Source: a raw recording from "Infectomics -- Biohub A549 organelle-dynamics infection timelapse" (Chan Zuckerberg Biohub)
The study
Live A549 human lung adenocarcinoma cells carrying fluorescent organelle reporters are filmed on Mantis, a combined label-free and light-sheet microscope, with or without virus. With this marker the archive lists an uninfected control (9 fields, well B1) and dengue virus at MOI 5 (9 fields, well B2).

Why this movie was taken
It is one control field from well B1, with no virus or vehicle added, for comparison with the dengue well. It was not chosen for what it shows and may be uneventful. Top panel: fluorescence, green = H2B (nucleus), magenta = CAAX (plasma membrane). Bottom panel: label-free phase of the same field, one plane. No channel reports infection. 0.182 µm per pixel; 44 frames, 28.1 min apart, from 4 h to 24.13 h after the plate's other wells were infected (taking the archive's 'hours post perturbation' as the first frame). Fluorescence is a projection that may not span the cells' whole depth, shown with gamma 0.7 and fixed contrast; the brightest parts can saturate. Bleaching, drift and focus were not corrected. Fields of one well can overlap, so they are not independent replicates.

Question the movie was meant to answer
How do the nuclei, plasma membranes and overall shape of uninfected A549 cells look and behave over about 20 h, as a baseline for the infected well?

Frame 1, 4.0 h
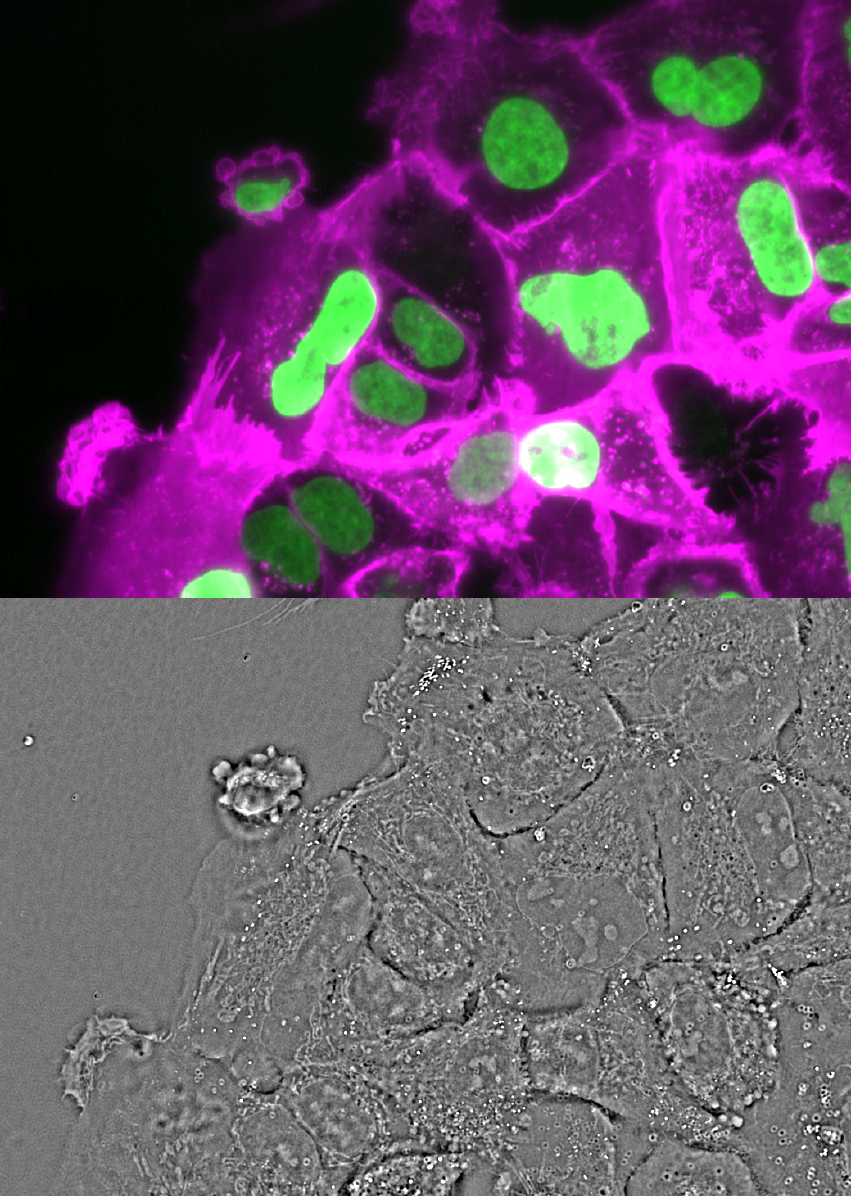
These A549 cells are an adherent lung epithelial carcinoma line, growing here as an island with a free edge facing bare substrate. H2B, a core histone, reports chromatin. CAAX is a lipidation motif that anchors the reporter to the inner face of the plasma membrane, and some of it normally cycles through endosomes. With no virus added, the field probes ordinary spreading, migration, division and death, the baseline against which dengue effects must be judged.

The island is mostly spread and in interphase: H2B fills smooth-edged nuclei with dark nucleolar gaps that match nucleoli in phase, and no condensed mitotic chromosomes are evident. CAAX outlines contacts, fine protrusions and overlapping edges, while internal puncta are probably endocytic vesicles. Reporter levels vary widely between cells; the nearly CAAX-free cell edged by its neighbours' spiky protrusions is intact in phase, so it is a low expresser rather than a gap.

Several nuclei are lobed or dumbbell-shaped, and one is very large and irregular, probably reflecting the line's aneuploidy or earlier faulty divisions; closely paired nuclei could also be binucleate cells. Just off the edge, a small rounded cell is covered in blebs around a shrunken nucleus, suggesting death, although a single frame cannot establish this. Abnormal nuclei and blebbing therefore already occur without infection.

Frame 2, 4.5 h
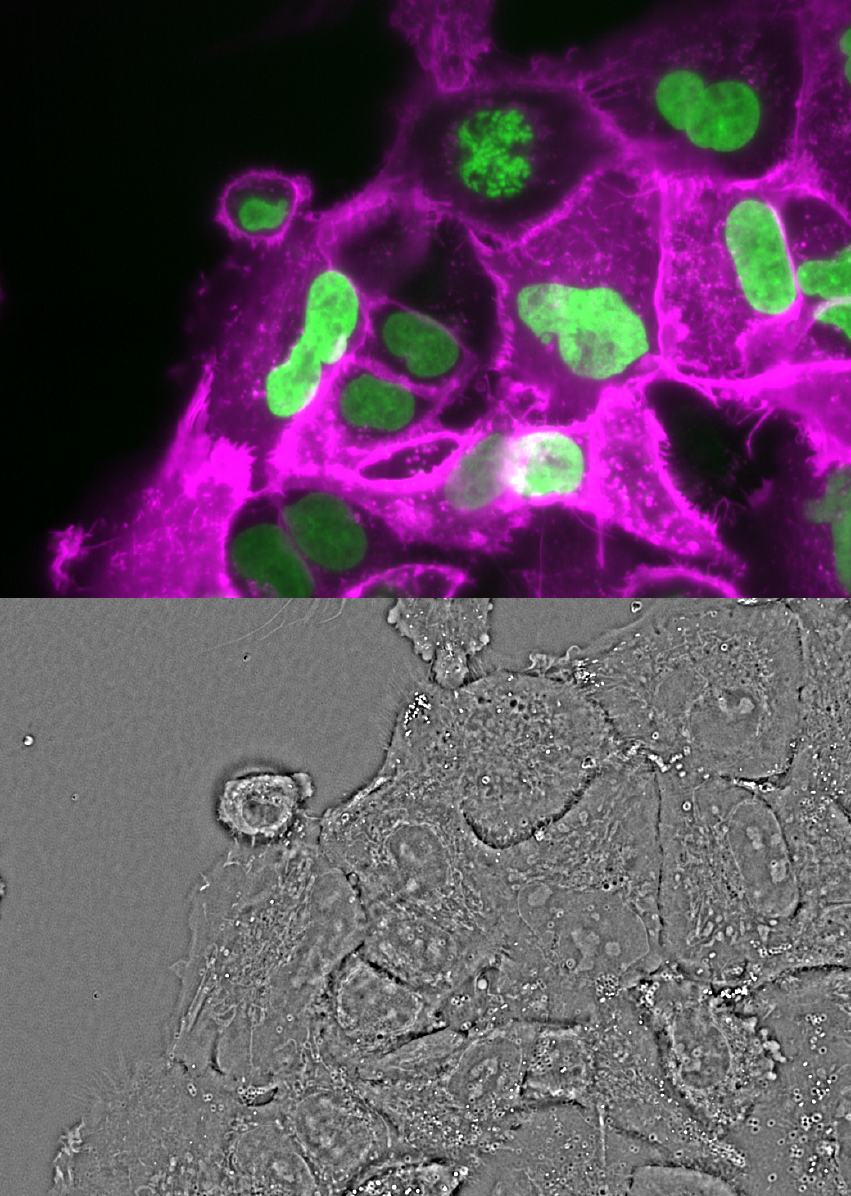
One cell near the top of the island has entered mitosis. Its smooth interphase nucleus has become separate clumps of condensed H2B-labelled chromatin, and phase no longer shows its nuclear outline or nucleoli. This fits late prophase or prometaphase, when cyclin B-CDK1 and condensins compact chromosomes and the nuclear envelope breaks down. The chromosomes partly surround a clearer centre, perhaps an early prometaphase ring around the forming spindle, but they have not aligned into a plate. The cell still keeps a broad footprint, so rounding is incomplete.

The small cell off the edge has lost most of its blebs and now has a smoother membrane with short spikes and one side protrusion. Its nucleus remains compact but unfragmented, so my earlier suggestion of death is weakened; reversible, actomyosin-driven blebbing in a poorly attached cell is a real alternative.

At the lower free edge, the large CAAX-rich ruffle has shrunk, showing ordinary membrane turnover. The dumbbell and giant nuclei persist without condensing.

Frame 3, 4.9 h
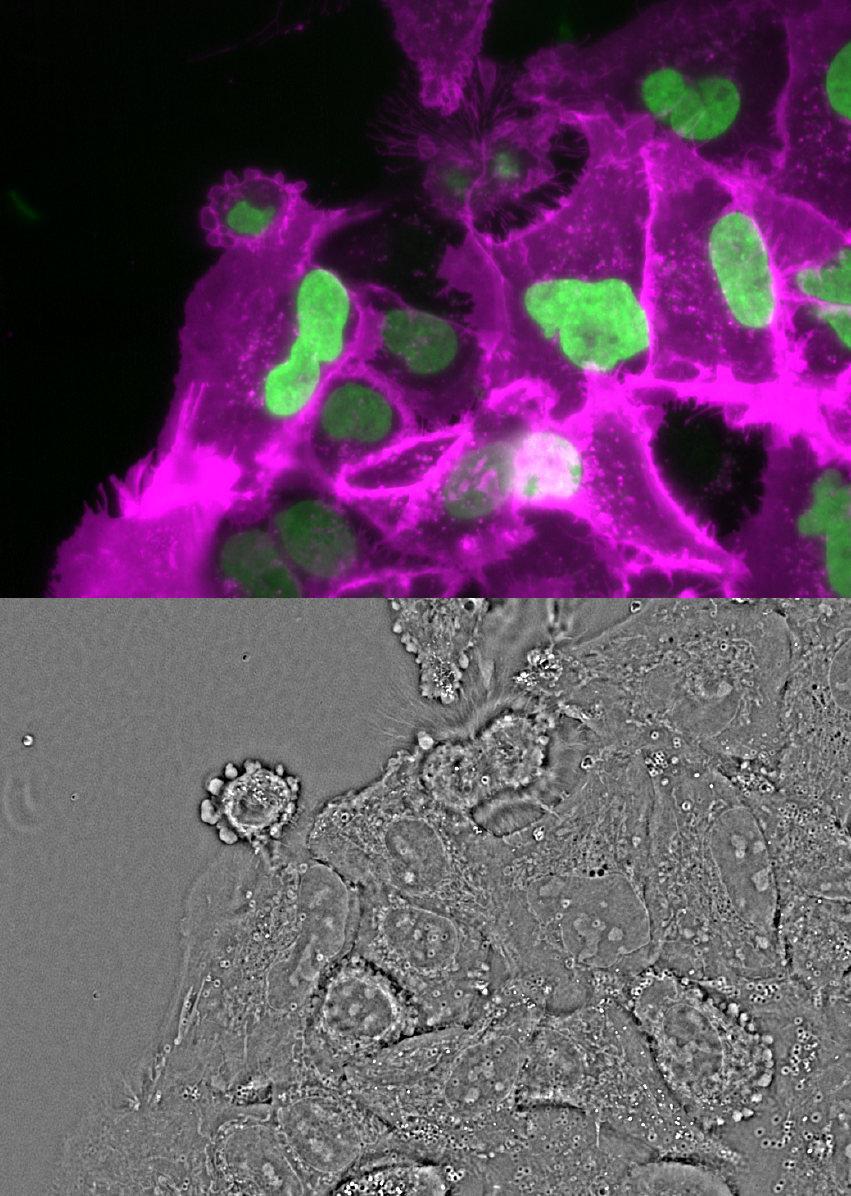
The mitotic cell appears to have gone from prometaphase to late anaphase or cytokinesis within 28 minutes, too fast for this sampling to catch metaphase. Its broad footprint has contracted into two rounded, phase-dense lobes, each with its own dim H2B mass about 10 µm from the other, which suggests segregated chromatids with an actomyosin ring pinching between them. The faint H2B probably reflects chromosomes lifted out of the fluorescence projection, not lost DNA. Long membrane retraction fibres radiate across the vacated substrate; in other adherent cells, such fibres anchor dividing cells and guide respreading. Beside the dividing cell, a CAAX-rich neighbour pushes a broad, spiky-edged lamella against or over a cell that carries little of either reporter but has a clear nucleus in phase. Further inside, one low-CAAX cell has rounded up with a fringe of blebs around an uncondensed nucleus, another sign of active cortical contraction.

The small edge cell is covered in blebs again while its nucleus remains compact but unfragmented. This return favours dynamic blebbing over a straightforward death course, though slow death remains possible.

The lower-edge cell's CAAX-rich ruffle has expanded again, with new spikes, consistent with renewed actin-driven protrusion. The dumbbell and giant nuclei remain in interphase.

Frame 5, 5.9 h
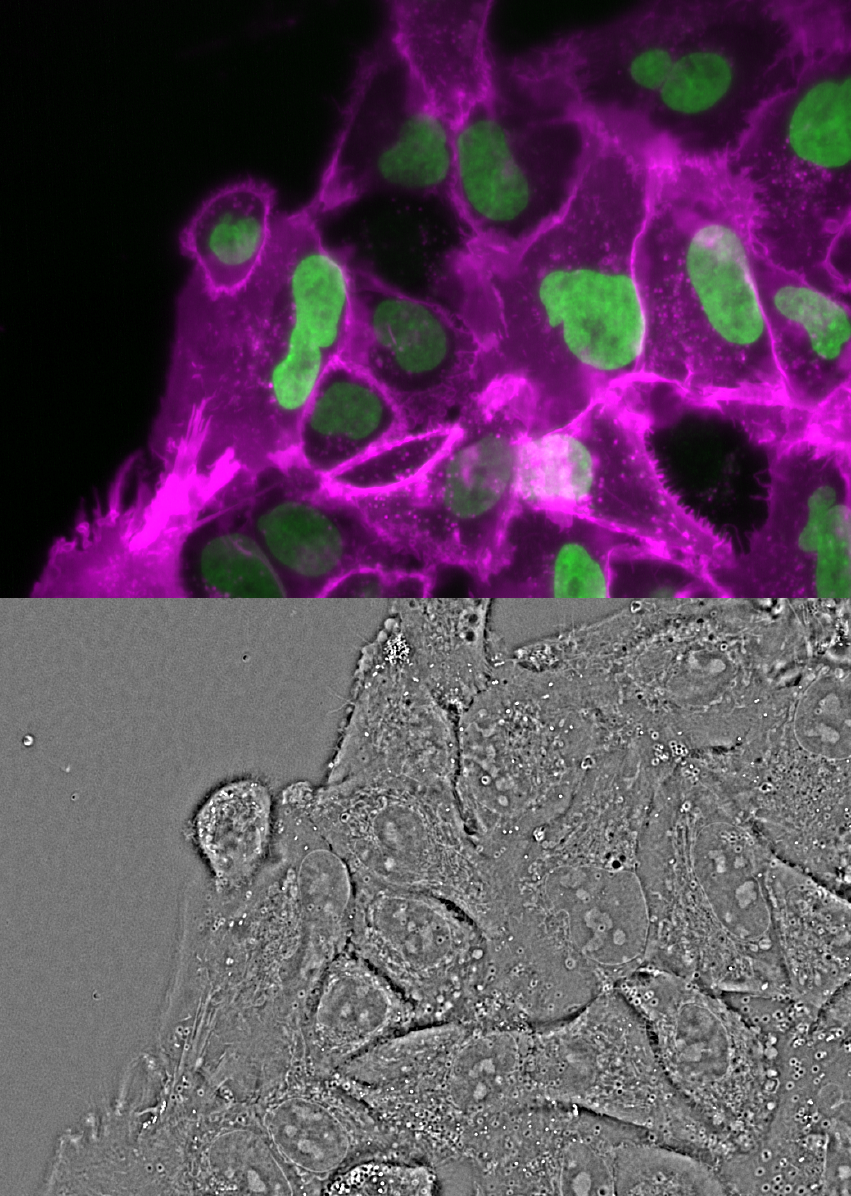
The mitotic cell has completed division, and its daughters have gone quickly from rounded lobes to flattened interphase-like cells. By 5.4 h both had respread and H2B filled two narrow nuclei; by 5.9 h these are broader and smoother, and nucleoli are visible in phase. Nuclear envelopes have probably reformed as chromatin decondensed, while renewed adhesion and actin-driven protrusion spread the cells. CAAX marks membrane between the daughters, but final abscission cannot be resolved, partly because a CAAX-rich neighbour has spread down to the notch between them and its tip meets them there. Recovery of H2B signal supports the earlier idea that the chromosomes had lifted out of the projection.

The small edge cell stayed blebbed at 5.4 h, then became smooth and elongated with its nucleus still unfragmented. This second loss of blebs further favours reversible cortical contractility over death.

The spiky lamella beside the cell low in both reporters has receded. The giant and lower dumbbell nuclei remain uncondensed.

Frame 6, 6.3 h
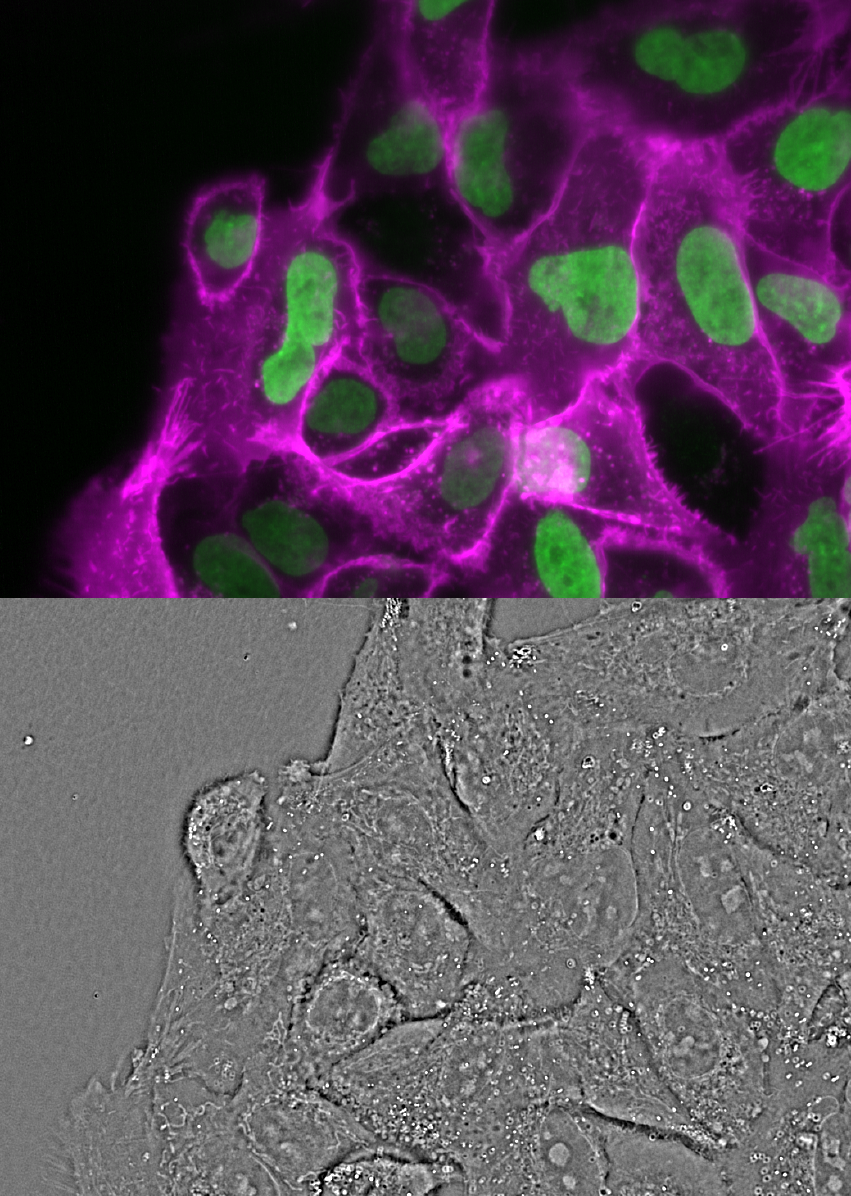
The island is remodelling its edges and contacts this interval, with no new division or death evident. The lower-edge cell's CAAX-rich ruffle has thinned again, leaving a bundle of spikes and a flatter lamella. This second rise and fall suggests repeated cycles of actin-driven protrusion and retraction rather than sustained advance.

Beside the daughters, a neighbour's membrane sheet has drawn back to a narrow border, and the low-CAAX cell there now shows a tapered corner. The spiky border around the other low expresser has also smoothed as that cell's outline lengthened. Overlap between these cells is evidently adjustable.

The small edge cell stays unblebbed, elongated and intact, further favouring survival. The daughters remain spread, though one nucleus is now narrower and indented, probably deformed by its surroundings. The paired nuclear bodies at the upper right now look like one waisted nucleus; they may be connected lobes, but overlap is possible. The dumbbell and giant nuclei persist uncondensed.

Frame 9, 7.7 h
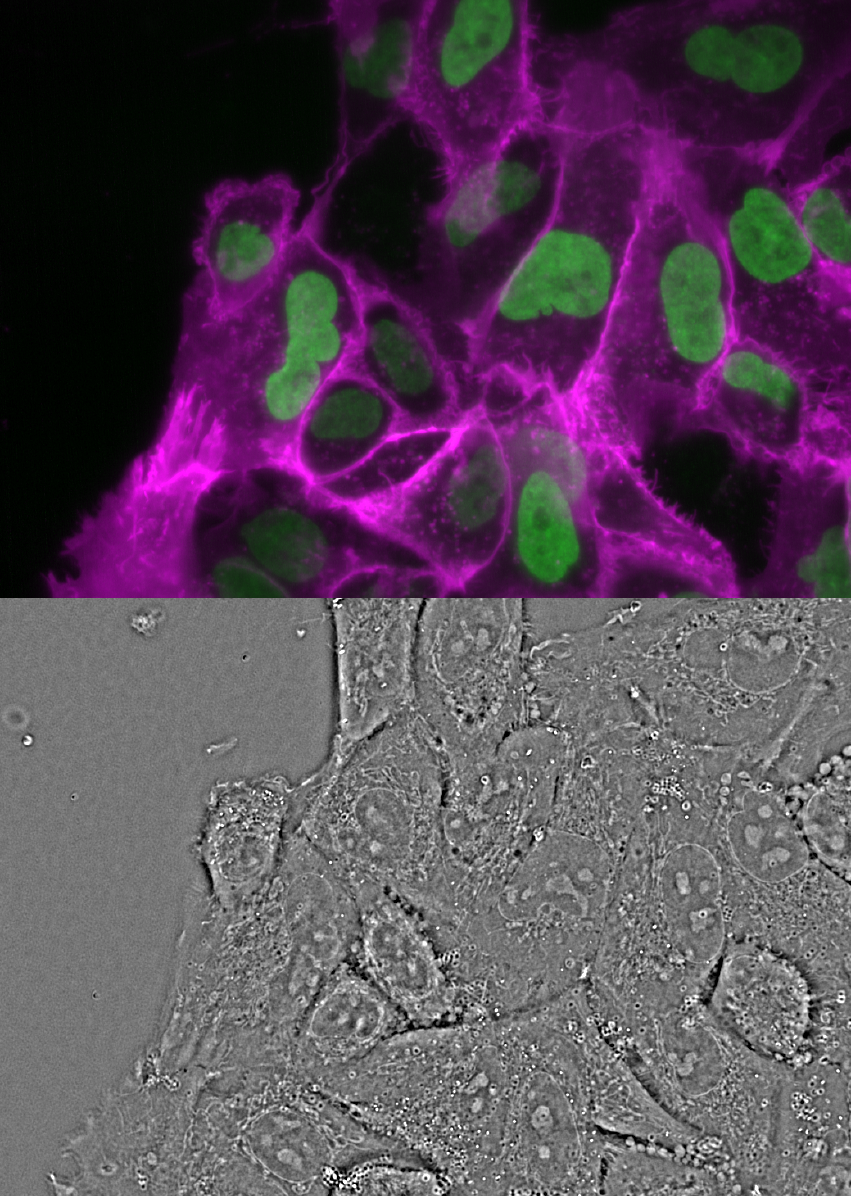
Two interphase cells have drawn in their footprints. A low-CAAX cell inside the island became narrow and phase-dense by 7.3 h, and a cell toward the right compacted between 7.3 and 7.7 h. Their H2B is neither condensed nor fragmented, so neither mitosis nor apoptosis is evident; actomyosin contraction or weakened adhesion is more likely, although pre-mitotic rounding remains possible.

The daughters' nuclei have moved steadily apart, from about 15 to 34 µm, as one travelled along the free edge and the other deeper into the island. The CAAX-rich neighbour that had reached their cleft has wedged between them: its body and nucleus follow its tip inward, and by 7.7 h its membrane overlies the deeper daughter's nucleus. The doubly dark cell touches both from the other side. Invasion by neighbours, as well as the daughters' own migration, therefore probably keeps these sisters from staying paired.

A CAAX-bearing sheet now masks part of the right-hand low expresser, whose nucleus remains visible in phase, another case of overlap. The lower-edge ruffle has broadened again. The small edge cell blebbed by 7.3 h and then formed a broader, ruffled border, further support for reversible contractility. The giant nucleus stays uncondensed but has changed from lobed to flat-sided, probably under changing cytoskeletal or neighbour forces.

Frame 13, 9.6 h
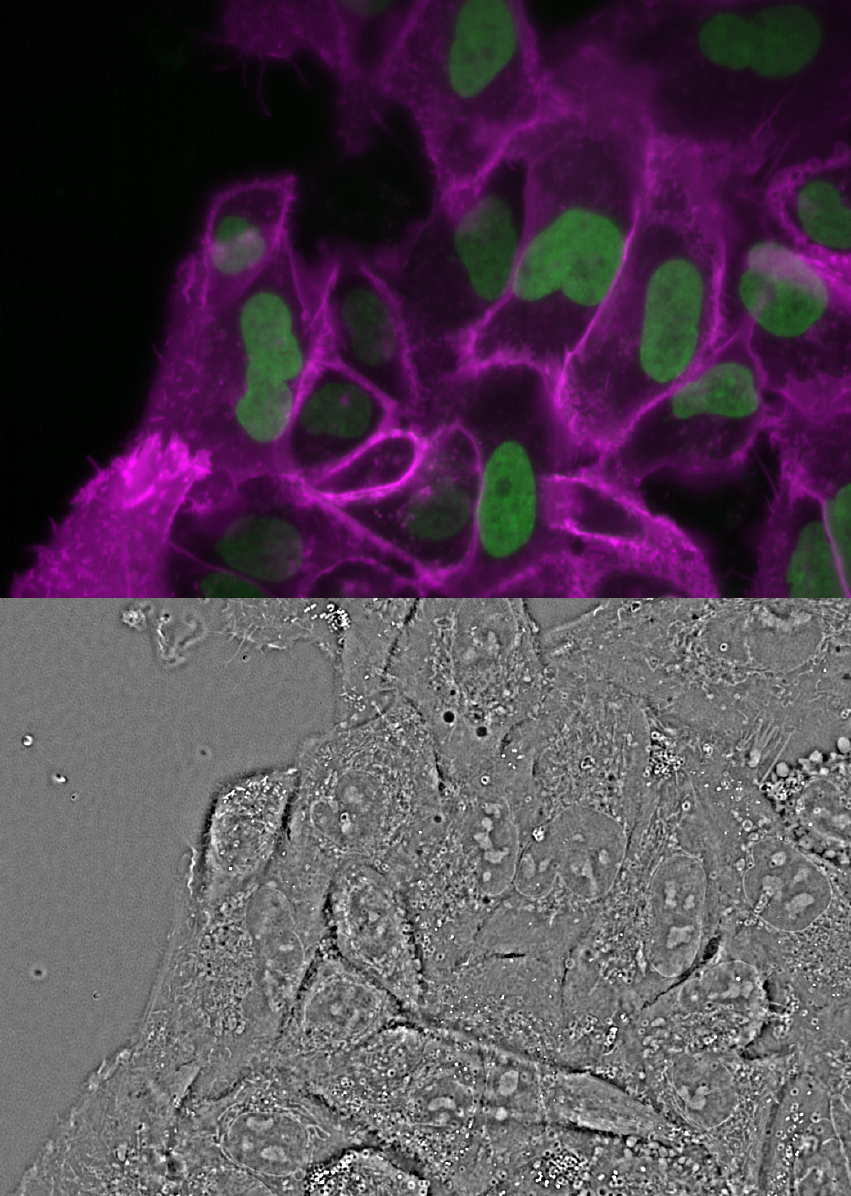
The cell toward the right that had compacted by 7.7 h has respread, flattening and elongating by 8.2–8.7 h with a single uncondensed nucleus. Its rounding was therefore not the start of mitosis; a brief actomyosin contraction or weakening of adhesion followed by re-adhesion fits better. The inner low-CAAX cell remains narrow and phase-dense, though its nucleus is intact.

A CAAX-rich cell has narrowed since 8.7 h into a straight-edged spindle lying across a low-CAAX cell with a bright H2B nucleus. Its two tapered ends emerge on opposite sides of that nucleus, outlined by its own membrane, which suggests tension along its length. Its own nucleus, beside the bright one at 8.7 h, has slid out of sight, apparently under or over it.

The deeper daughter's nucleus has lost most of its CAAX overlay and turned upright against the giant nucleus as overlapping membrane withdrew. Its sister has nearly left the field, and a CAAX-rich lamella now spreads there over bare substrate. The giant nucleus has become bilobed again, supporting reversible deformation by surrounding forces.

The small edge cell has exchanged ruffles for a smooth, pointed outline. No new division or death is evident.

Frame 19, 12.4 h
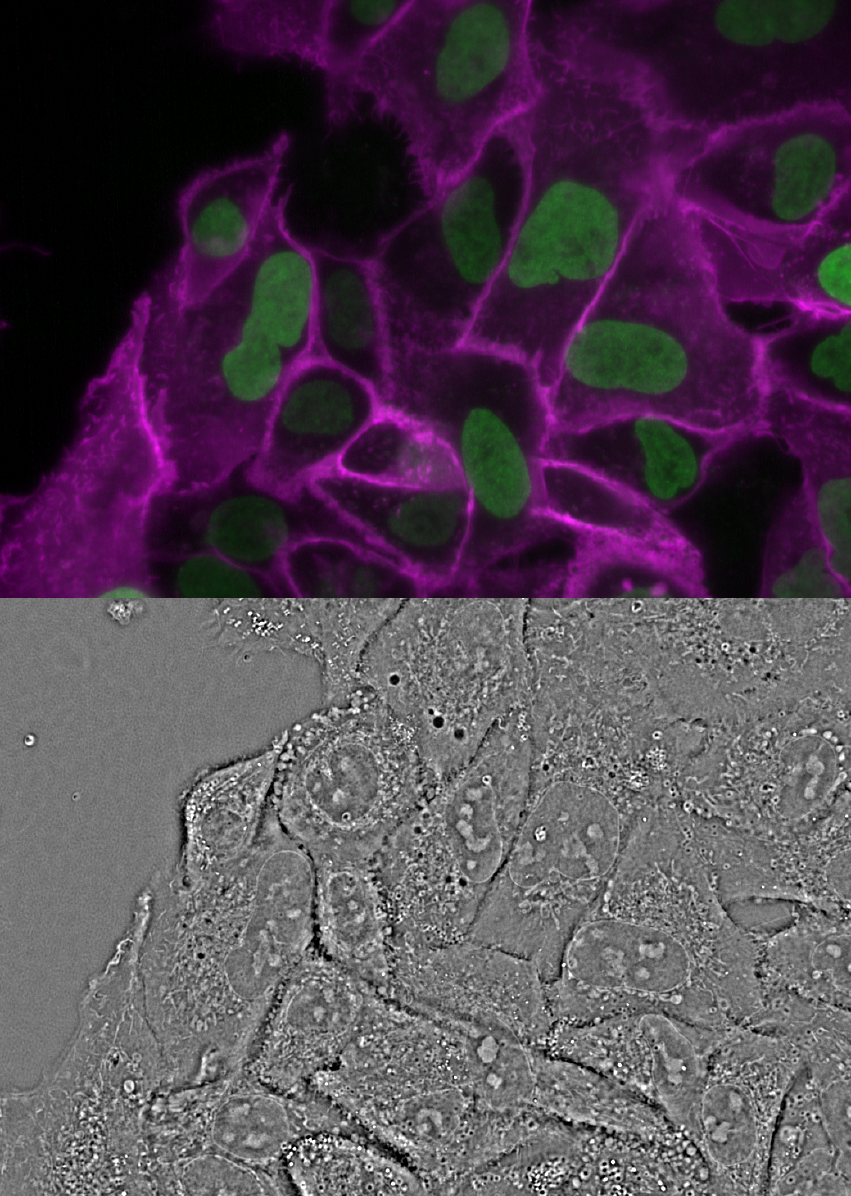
The island is tightening its packing, with several broad membrane overlaps resolving into narrower CAAX-marked contacts. The lower-edge cell's ruffle collapses between about 10.6 and 11.5 h, but this time its lamella extends as a tapered sheet along the free edge, overlying or abutting the dumbbell-nucleus cell. Protrusion has therefore produced some lasting advance, which qualifies my earlier view of repeated cycling.

The CAAX-rich cell lying across the H2B-bright cell shows how far a nucleus can travel inside a stretched body. Its nucleus appears at the opposite end by 10.1 h, roughly 30 µm from its place at 8.7 h, with CAAX-bearing membrane packed beside it; motor or actomyosin pulling is the likely cause.

A phase-dense cell at the right margin stays compact until about 11 h, then flattens with an uncondensed nucleus, another reversible contraction. Conversely, the doubly dark cell beside the free edge has drawn in, with a beaded border around an intact phase nucleus. Contraction is likelier than death so far.

Another interphase nucleus turns steadily from upright to nearly sideways as its cell widens, probably moved by cytoskeletal forces. The giant nucleus is less deeply bilobed again, and the small edge cell survives. No division or death is evident.

